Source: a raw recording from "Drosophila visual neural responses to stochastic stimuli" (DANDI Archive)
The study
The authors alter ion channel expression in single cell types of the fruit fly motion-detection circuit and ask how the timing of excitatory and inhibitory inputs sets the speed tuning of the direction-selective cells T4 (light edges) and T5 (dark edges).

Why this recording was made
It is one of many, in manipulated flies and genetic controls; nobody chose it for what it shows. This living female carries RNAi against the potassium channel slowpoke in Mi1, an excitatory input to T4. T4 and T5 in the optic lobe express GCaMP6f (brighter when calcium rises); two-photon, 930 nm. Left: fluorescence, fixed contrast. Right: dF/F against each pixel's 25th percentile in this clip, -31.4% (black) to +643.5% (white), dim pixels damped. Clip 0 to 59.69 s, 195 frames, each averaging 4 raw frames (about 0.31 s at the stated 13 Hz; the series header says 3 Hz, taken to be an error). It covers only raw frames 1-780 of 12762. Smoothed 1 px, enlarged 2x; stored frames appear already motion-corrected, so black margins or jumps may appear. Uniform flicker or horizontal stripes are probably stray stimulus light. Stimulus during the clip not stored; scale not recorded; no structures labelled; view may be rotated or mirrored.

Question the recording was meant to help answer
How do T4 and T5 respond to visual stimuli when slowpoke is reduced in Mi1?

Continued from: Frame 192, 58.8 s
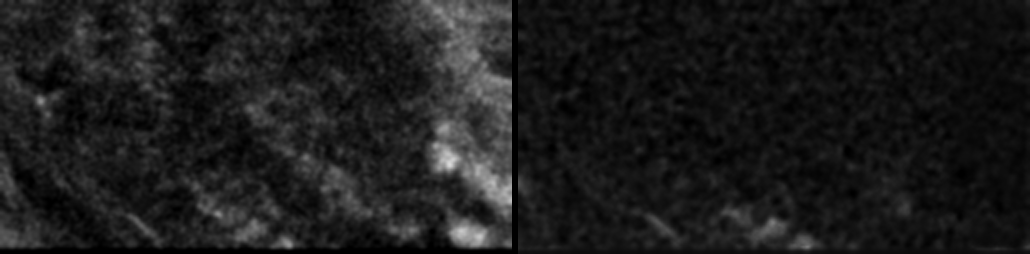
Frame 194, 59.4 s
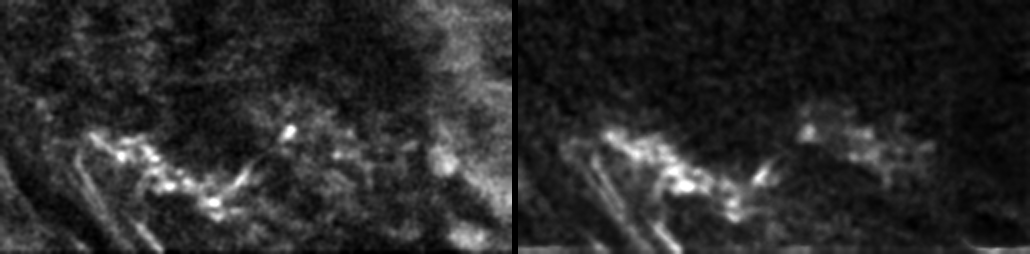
The T4 response is spreading quickly from its starting border, following nearly the route of the first bright-edge response. At 59.1 s a hooked loop on a thin stem and an elongated swelling brighten together with the straight neurite beside the dark gap. By 59.4 s the loop, stem and neurite are in nearly the same places, but now belong to a continuous jagged chain of beads, from which a slender branch rises toward one bright bead. Such chains could be neighbouring terminals or tufts, and the two parallel fibres near the chain's end perhaps their axons or neurites.

The patterns at 59.1 and 59.4 s closely match those at 11.1 and 11.4 s, 48 s earlier. Both come while screen light is rising, so the same edge has probably been shown again and has recruited the same columns in the same order.

Recruitment around fixed structures suits calcium. Thin dF/F edges at the image margin reveal a small shift, but the rounded clumps keep their pattern. This repeatability shows that T4 can respond consistently with slowpoke reduced in Mi1, while saying nothing about whether the response is faster or slower than normal.

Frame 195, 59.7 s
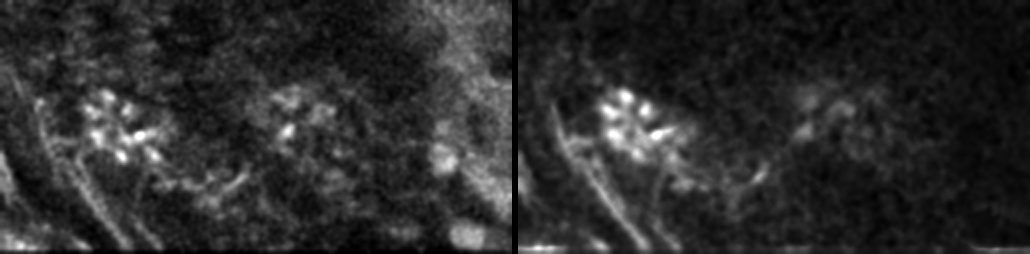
The T4 response has moved on to the next columns, and within 0.3 s the continuous chain becomes two separate patches. Its low middle fades to a faint trace, while about six compact swellings, probably terminals or tufts, form a loose cluster farther from the starting border. The second patch, around the lone bead, becomes a dimmer group of small loops. Calcium falling in the middle as it rises in columns ahead would make this change. The bundle beside the dark gap lengthens into a thick, continuous tract, perhaps axons of the newly active cells.

Hooked loop, dipping chain, then two patches with a longer bundle repeats the order and pace from 11.1 to 11.7 s. Both sequences came as screen light rose, so a repeated bright edge is the simplest cause. The rounded clumps keep their pattern and shift by less than a raw pixel, so a retraced movement of the tissue is unlikely.

The clip ends mid-response, before decay can be measured. T4 responds robustly with Mi1 slowpoke RNAi, but without edge speeds and control flies this does not show how its tuning has changed.

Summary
T4 and T5 compare excitatory and inhibitory inputs offset in space and time to detect moving light and dark edges. Here GCaMP6f reports their calcium while Mi1, a T4 input, carries slowpoke RNAi. The population was mostly quiet, interrupted by five brief responses: about 10.5 to 13.5 s, 22.5 to 25 s (weaker), 33 to 36.5 s, 46 to 48.6 s (weaker), and from 58.5 s to the end.

These are probably visual responses. The whole field brightened and darkened by similar amounts in empty and labelled areas, as stray screen light would. Responses one, three and five came as it brightened, two and four as it darkened, and the cells stayed silent at steady levels. Other flies of this dataset, including genetic controls, share this light cycle or respond near the same times. In the first four, activity crossed the field in roughly 2 s, while the rounded clumps kept their pattern within about two raw pixels. Movement was therefore real but small.

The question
This movie answers it only in part. With slowpoke reduced in Mi1, the circuit still gives strong, brief, repeatable responses. From other work, T4 answers ON edges and T5 OFF edges (PMC7069908), so T4 probably dominates responses one, three and five, and T5 two and four. Neither is proven, since both share one indicator. Whether knockdown changes speed tuning stays open: edge speed, direction and contrast are not stored, frames 0.3 s apart are coarse, and knockdown strength is not shown. Several speeds, many flies and genetic controls are needed.

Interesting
First, direction alternated in pairs: one and two swept from the border where the gap's fibres leave the field, three and four swept back, and five repeated one. The two ON sweeps lit largely different processes (11.4, 35.1 s), as direction-specific subtypes and layers should. I am confident of the travel directions, less so of the layers. Map each direction with labelled layers.

Second, ON responses were about twice as strong per site as OFF responses, or a little less, and covered several times more area. Two other Mi1 slowpoke RNAi flies also showed stronger ON peaks. This could be normal, depend on the imaged plane, or involve knockdown. Compare matched planes in stable controls; the controls examined moved too much to judge amplitude.

Third, beads stayed above half peak for about 0.7 s with ON edges and 0.5 to 0.6 s with OFF edges. If real, this could mean longer T4 excitation, but the difference is less than one frame and GCaMP6f blurs it. It is speculative; test at the full 13 Hz or faster, in knockdown and control flies, with known speeds.

